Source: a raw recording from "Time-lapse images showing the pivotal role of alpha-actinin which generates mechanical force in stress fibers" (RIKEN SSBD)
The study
The authors express an shRNA against all four isoforms of the actin crosslinker alpha-actinin, or a non-targeting shRNA, in mouse C2C12 myoblasts. They record stress fibers by confocal time-lapse, GFP-actin by FRAP, and migration of sparse cells on fibronectin-coated glass or 2.3 kPa polyacrylamide gel.

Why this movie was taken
It is one of many recordings in a single-cell migration assay comparing knockdown and control cells on the two substrates. This one shows knockdown cells (a knockdown, not a knockout) on glass, seeded sparsely and grown overnight. Single panel, phase contrast only, no fluorescence; 37 C, 5% CO2. 25 frames, 10 min apart, 0 to 240 min; 0.441 µm per pixel, field 353 x 265 µm. No stimulus or drug is recorded. Of 7 focal planes 2 µm apart, one (the sharpest overall) is shown throughout. Contrast is fixed, so bright halos can clip; drift and background are not corrected. Stationary blurred rings or shading and whole-field brightness changes are probably instrumental (inferred). Nobody chose this recording for what it shows; it may be uneventful.

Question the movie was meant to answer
How do alpha-actinin knockdown myoblasts on glass move and change shape over 4 hours?

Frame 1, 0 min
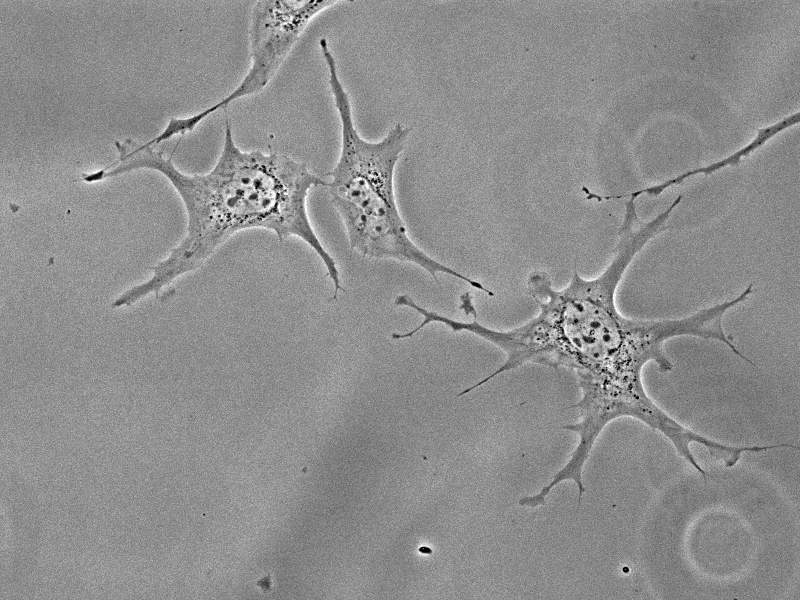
These are mouse myoblasts, mononucleate muscle precursors that crawl by pushing out actin-driven protrusions, anchoring them to fibronectin through integrins, and pulling the body and rear forward with myosin II. Alpha-actinin normally crosslinks actin filaments in stress fibers and helps link them to adhesions. Knocking it down asks whether a cell with less crosslinker can still balance protrusion, grip and rear release on stiff glass.

Three cells lie largely in view, with parts of two more at the edges. All are well spread and attached, with intact nuclei, prominent nucleoli and phase-dark granules, probably lysosomes or lipid droplets, clustered around the nucleus. None shows a single broad lamellipodium. Instead they extend several narrow arms, and the largest cell, about 180 µm across, has branched arms in nearly every direction. The smooth concave edges between arms suggest the cortex is still under tension between discrete anchorage points, so contractility is probably not abolished. Such competing arms could cancel one another's pull, or be tails that failed to detach; one frame cannot say.

The two neighbouring cells touch through a slender process, so they may not move independently. Phase contrast shows neither stress fibers nor knockdown level, and without a control here this shape cannot be attributed to alpha-actinin loss.

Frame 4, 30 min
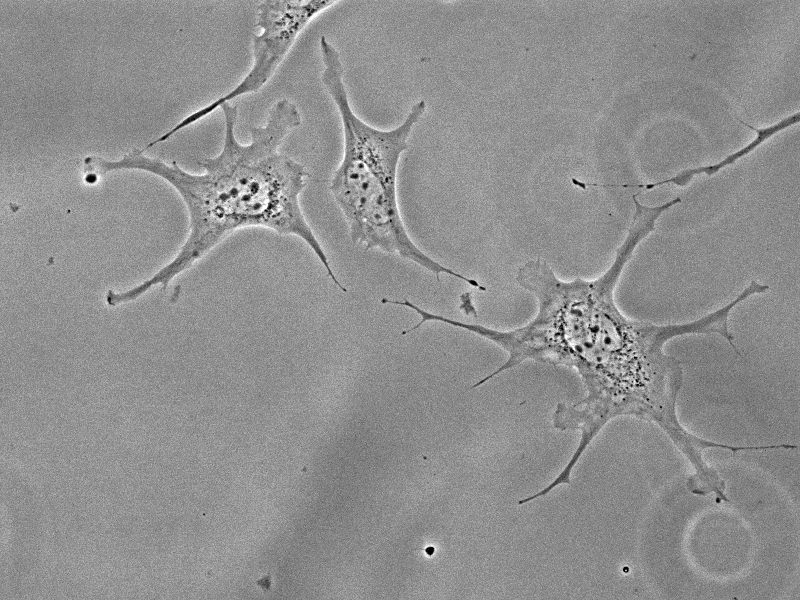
The cells are rebuilding their edges vigorously, but protrusion already carries only one of them along. The middle cell's nucleus climbs about 7 µm toward the fork between its two upper arms, while the nuclei of the left and largest cells end within about 3 µm of where they began. Flat lobes, probably branched-actin lamellae, grow from the concave edges between arms. The left cell's upper edge ruffles at 10 min, then sends a lobe about 20 µm outward by 30 min. The largest cell opens lobes on several sides at different times, and its right-side lobe collapses into a narrow strip after 10 min. With no side winning, this cell has no lasting front. The middle cell's long, thread-like upper arm swells from 20 min into a flat strip, so a thin arm can still be refilled.

Rear release also works, at least in part. The upper cell's tail draws back within 10 min, and a dark remnant near its former tip rounds into a bead, probably cell material left on the glass. The tail at the right edge, by contrast, thins to a thread while its tip stays anchored. The bridge between the two neighbours parts by 30 min, leaving at most a faint strand, so that link was transient.

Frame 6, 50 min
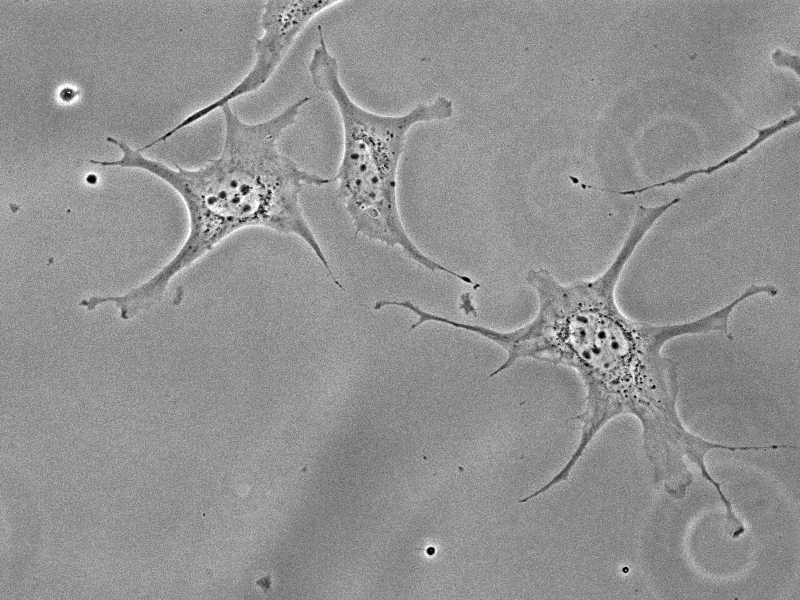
The cells are making new arms out of failed lobes, which helps answer whether the arms are tails that did not detach: some clearly are not. The left cell's upper lobe advances until 40 min, then narrows to a pointed spike by 50 min, and its blunt upper-left arm tip becomes two prongs. Probably the tip stays gripped by integrins while the lamella beside it collapses or is pulled in by myosin. This cell also sends a narrow process from its right side to, or nearly to, its neighbour, renewing the lost contact.

The middle cell keeps travelling: its nucleus moves another 8 µm or so toward the fork of its upper arms as the upper-right one lengthens about 13 µm and the upper one widens near its tip. The largest cell shifts its protrusion: a new lobe grows about 30 µm from its lower margin while the earlier lower-left lobe withdraws. Its nucleus moves about 4 µm toward the new lobe, perhaps a beginning of polarity, but most arms hold. At the right edge, the stretched tail's anchored tip breaks into beads, suggesting slow, incomplete release.

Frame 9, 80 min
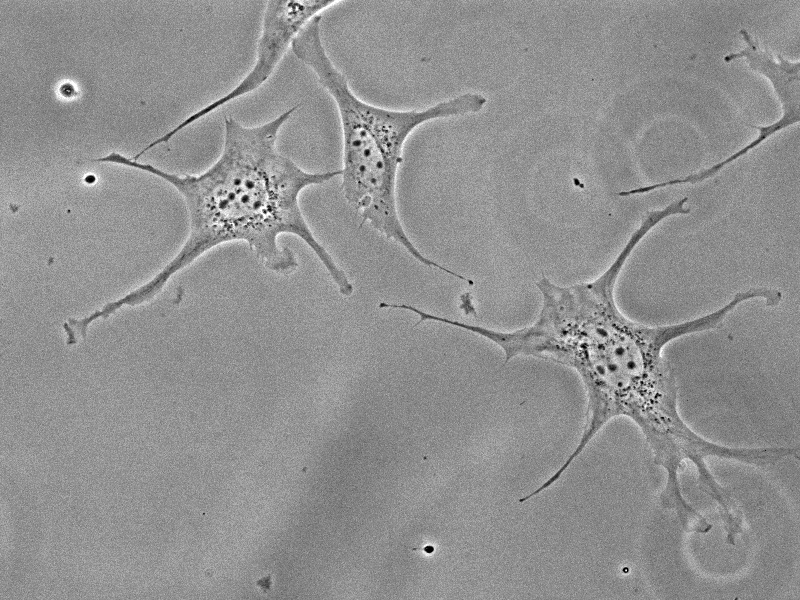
The cells are restarting growth in arms that had looked spent, so a thin arm here is not necessarily a tail awaiting release. The left cell's pointed lower-right arm thickens by 70 min and ends in a broad, blunt tip by 80 min. The largest cell's thread toward the right edge likewise fills into a flat strip, and the spike at the end of its lower-right arm spreads into a small fan. Probably their adhesions persist as footholds where actin assembly can resume, perhaps guided by microtubules.

The largest cell's polarity strengthens: its nucleus moves roughly 10 µm toward its lower-right arms. Yet its lower lobe narrows into a branch beside that older arm, and most opposing arm tips hold, so the body shifts without the whole cell following. The middle cell's nucleus climbs a further 7 µm, its upper-right arm lengthens about 15 µm, mostly after 70 min, and its refilled upper arm reaches the upper cell by 60 min and stays against it. The left cell opens another lobe from its lower margin.

At the right edge, the tail loses its thread to the beads, which stay on the glass, but it thickens instead of recoiling. Shedding the tip therefore did not complete retraction.

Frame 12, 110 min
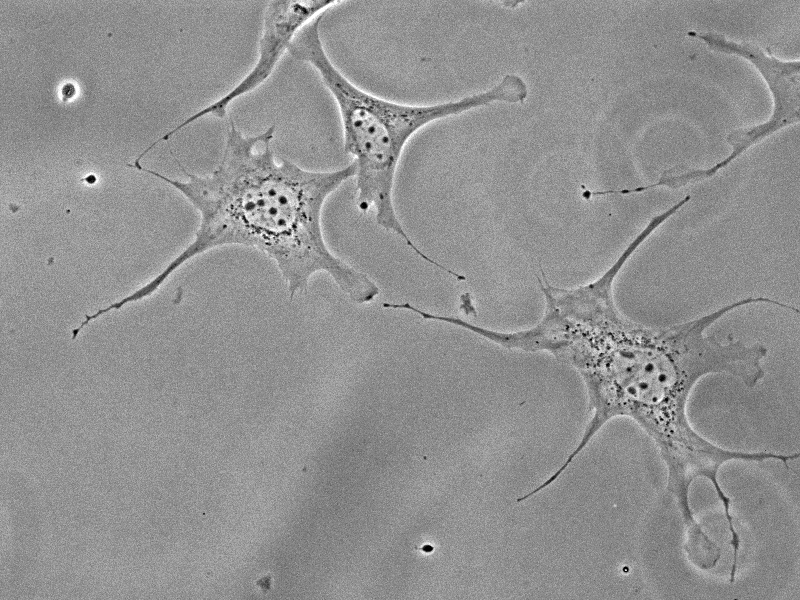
All three cells now couple protrusion to body movement. The left cell, until now nearly stationary, moves its nucleus about 13 µm toward its lower-right arm, which widens and advances about 10 µm. On the opposite side, the upper-left arm tip draws in about 15 µm by 110 min, while the fan at the end of the lower-left arm collapses to a beaded tip. Front growth and partial rear release are therefore coordinated here, probably by myosin pulling against stronger front adhesions.

The largest cell's nucleus also shifts about 15 µm, as a broad lobe opens between its right-hand arms, mostly between 90 and 100 min. Its left and lower-left tips do not yield, so the cell stretches. The middle cell's nucleus keeps climbing, about 10 µm, as its upper-right arm lengthens nearly 20 µm. Its broad rear margin withdraws and uncovers a round, dark body where a vacuole-like ring had lain, probably expelled cell material or debris it had covered, but the thin tail shortens only slightly.

At the right edge, the supposed tail regrows and meets its shed beads, so it was not committed to retraction.

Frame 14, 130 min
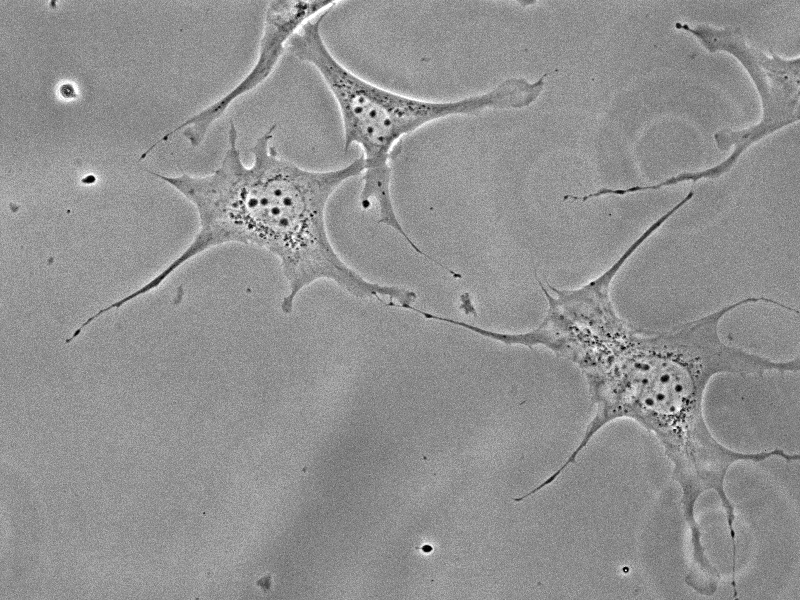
The cells keep advancing without a clean release at the rear, and they now move along and across one another. The left cell's lower-right arm meets the largest cell's left tip by 120 min and continues beside it, gaining about 17 µm overall. Neither arm visibly withdraws, so contact did not trigger obvious repulsion. Its nucleus moves only about 2 µm, so the earlier coupling of front growth to body travel has weakened.

The largest cell's nucleus advances another 9 µm as its right lobe grows past the field edge and its lower branch lengthens by roughly 12 µm. Its left and lower-left tips still hold, so the cell continues to stretch.

The middle cell's nucleus moves about 7 µm upward, leaving a narrow neck where the left cell's arm now reaches across its tail. The tail tip stays anchored; probably tension narrows the neck, though the crossing arm could also constrain it. At the right edge, the process grows about 9 µm past its old beads, confirming recovery.

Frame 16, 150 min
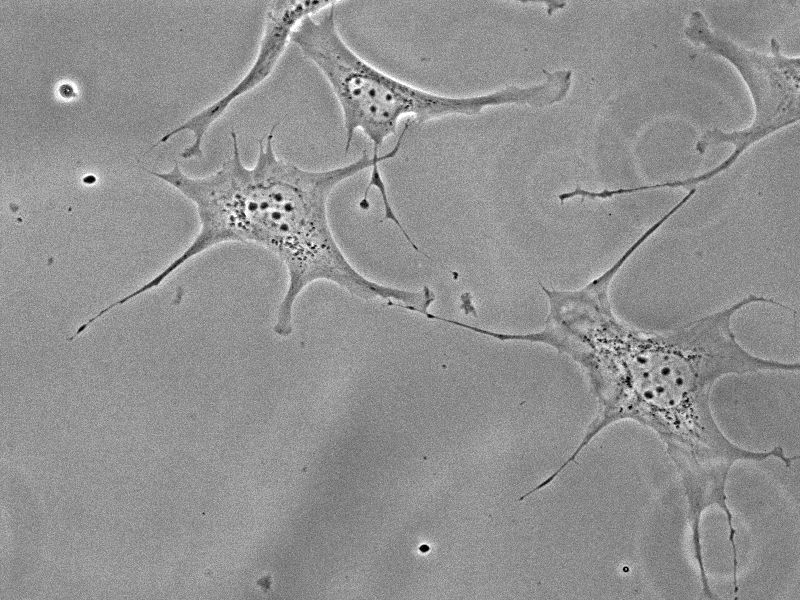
The middle cell now completes part of the rear release it had been missing. Its nucleus moves another 9 µm or so upward, and the tail thins from a broad strip to little more than a thread at the neck. Between 140 and 150 min the tip pulls off its anchor, drawing back roughly 15 µm and leaving a bead on the glass. Probably sustained tension finally broke the tip's adhesion or membrane. The upper-right arm loses its rounded lobe, then rebuilds a broader one about 12 µm farther on.

The left cell's crossing arm comes to reach some 20 µm past that tail, again without visible repulsion. Its end thins and bends along the middle cell's receding rear edge, so it may have stuck there and been partly drawn out rather than having grown unaided. The left cell also lengthens its lower arm by 9 µm. Its nucleus moves only about 2 µm, so protrusions still compete.

The largest cell stalls: its nucleus drifts back about 3 µm as its lower fan narrows. Its left tip shortens slightly, while its upper arm meets the right-edge cell's process by about 140 min and neither withdraws.

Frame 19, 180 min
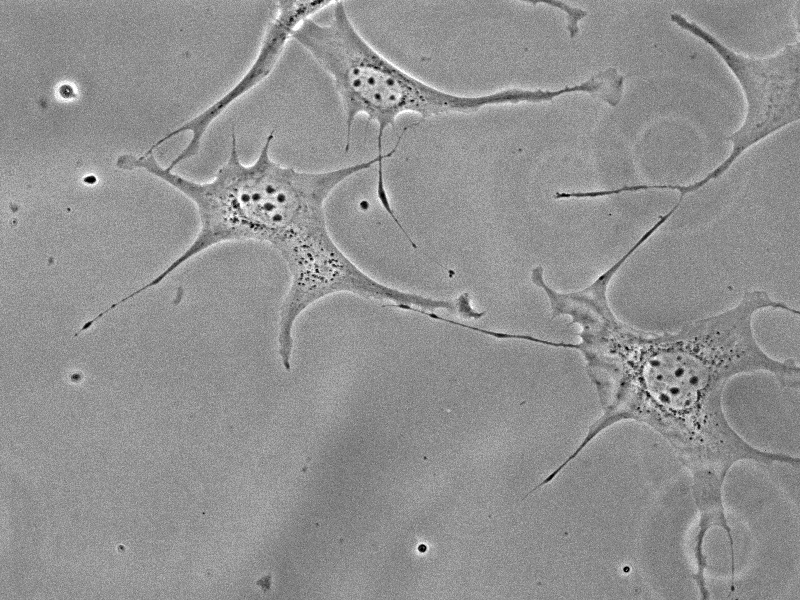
The left cell is committing cytoplasm to its lower arms without carrying its nucleus along, so organelle movement and nuclear travel separate. Granules below the nucleus move about 10 µm into the arms' base while the nucleus drifts about 5 µm the other way. Probably microtubule transport or cytoplasmic flow carries them. Both lower arms advance about 15 µm, the right one reaching cell debris by 170 min. The opposite, upper-left tip, which had been retracting, instead fans out and meets the upper cell's process, restoring a competing pull.

The middle cell's leading arm narrows at 160 min, then rebuilds its lamella and gains over 20 µm in all. Its nucleus moves about 6 µm, and the remaining tail tip holds, so rear release has stalled after one step.

The largest cell resumes a slow rightward shift, about 6 µm. Its left margin draws in and scallops beside a still-anchored arm, consistent with contraction between footholds, yet a nearby spike broadens into a lobe.

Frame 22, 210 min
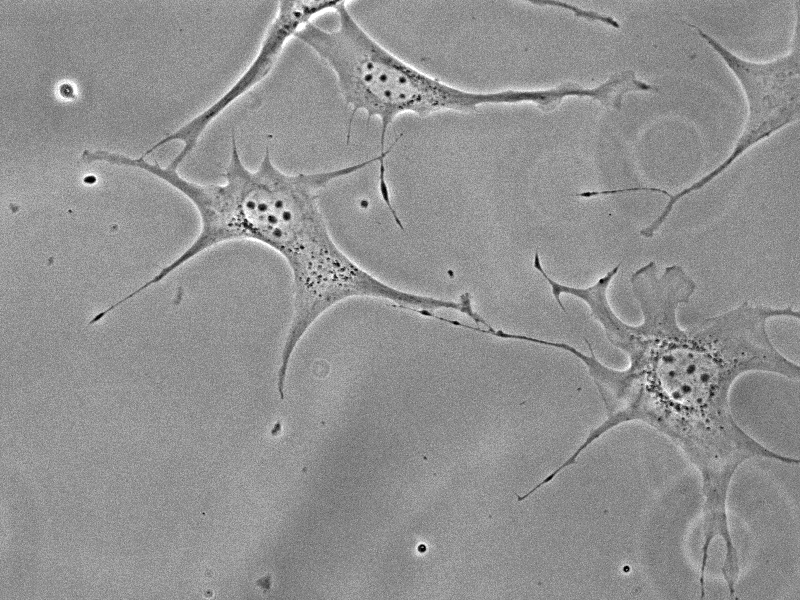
The largest cell opens a new front while giving up part of its old edge, so protrusion and release are active but poorly aligned. A bud on its upper margin at 190 min becomes a fan about 30 µm tall by 210 min, probably a branched-actin lamella. Meanwhile the left margin hollows out between arms that remain anchored, and the nucleus shifts only 5 µm rightward, not toward the fan.

Its upper arm draws back nearly 30 µm and parts from the right-edge cell by 200 min. At 190 min a thin thread still joins them while a branch of that cell extends down it, reaching about 24 µm by 210 min. The branch could have grown along the thread or been drawn out by the retreating arm.

The middle cell stops climbing and turns: its nucleus moves 5 µm along its long leading arm. Its tail shortens about 7 µm, mostly after 200 min, while the leading fan narrows to a spike.

The left cell lengthens its upper-left and lower arms by about 15 µm each. Its lower-right arm passes the debris and touches the largest cell's arm again by 200 min. Its nucleus moves about 6 µm toward the lower arms, consistent with opposing pulls. A short upper spike retracts, leaving a bead.

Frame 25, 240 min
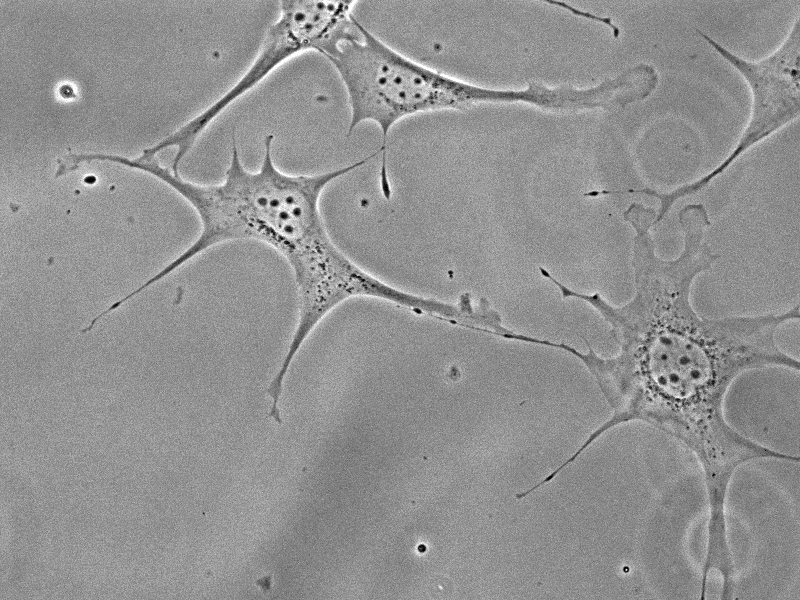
The largest cell now brings protrusion and body movement into better alignment. Its upper fan advances about 25 µm, its notch deepening to leave two lobes, and fills the space beside its upper-left arm. Granules enter the fan's base and the nucleus shifts roughly 6 µm toward it, probably as actin growth is followed by contractile and microtubule-based transport. One lobe meets the right-edge cell's process by 230 min and grows past its tip. Yet the lower and left arms still hold.

The middle cell continues rear release: its tail tip retracts about 15 µm and its nucleus advances 6 µm along the leading arm, although its front cycles between fan and spike with little gain. Behind it, the upper cell's nucleus moves into view beside the middle cell's upper arm, so the two bodies come close without visible recoil. The left cell lengthens opposing arms by 10–12 µm, while its crossing arm withdraws about 10 µm. Its retracted upper spike regrows to its bead.

Over four hours, these knockdown cells protrude, pull and release, but competing anchored arms probably limit net travel. Without controls in this recording, alpha-actinin's contribution remains unresolved.

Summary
These knockdown myoblasts move by a contest between arms: actin growth extends several at once, adhesions hold their tips, and probably myosin pulls the body toward whichever side wins. The cells start at different times. The middle cell's nucleus climbs from the outset, about 15 µm by 50 min and nearly 50 µm by 150 min, then turns along its long leading arm after 180 min. The left and largest cells first open and collapse lobes on several sides with little travel. The largest moves about 35 µm between 50 and 130 min; the left makes one main shift, about 13 µm, between 80 and 110 min. Rear release lags. The middle cell's tail first thins, then its tip detaches between 140 and 150 min and retracts again after 200 min. The largest cell keeps its lower-left arm anchored throughout, then builds a new upper front from 190 to 240 min. The left cell sends granules into its lower arms by 180 min as its nucleus drifts the other way. Thin arms are often reused: several refill and regrow.

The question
The movie partly answers it. The cells stay spread and many-armed, repeatedly switching between fans and spikes, and their travel differs greatly. Comparing nuclei at 0 and 240 min, the middle cell moves roughly 55 µm, the largest about 40 µm and the left about 15 µm. The middle cell, pulled between two upper arms and with a tail that releases in steps, goes farthest; the left cell, with lasting opposed arms, goes least. That fits competing anchorage limiting travel, but three cells cannot establish it. Two non-targeting control recordings on glass also show many-armed cells, and the one undivided control cell that could be followed for four hours moved about 36 µm, within this range. In other work, depleting all alpha-actinin isoforms lowered traction without lowering myosin activity, and sparse crosslinking is proposed to make adhesions less stable and migration faster (PMC11347286). Without adhesion, traction or knockdown measurements, this movie cannot test that or say which behaviours come from alpha-actinin loss.

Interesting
1. Arms shed beads, then regrow to them: the right-edge process (50–130 min) and the left cell's upper spike (by 240 min). Residual membrane or matrix might guide regrowth. A control cell also sheds beads and regrows along a thread to one, so this is not special to the knockdown. Shedding is clear; guidance is uncertain, since regrowth along an old line could be chance. Membrane and integrin labels, with laser removal of beads, would test it.

2. The left cell's arm runs along the largest cell's left arm from 120 min to the end without obvious repulsion. Threads between cells can persist as arms part, as between the largest and right-edge cells at 190 min, so contacts may be adhesive. This could reflect weak contact inhibition or myoblast recognition before fusion. The contact is fairly clear, though overlap may not be adhesion. Cadherin imaging and controlled collisions with non-targeting cells would test it.

3. In the left cell, granules enter the base of the lower arms by 180 min and remain there at 240 min while the nucleus lags. Organelle transport may mark a future front, or the nucleus may be held by opposing pulls. The separation is clear, the cause unknown. Lysosome and microtubule labels, nocodazole and laser cutting of the opposing arm would distinguish these.

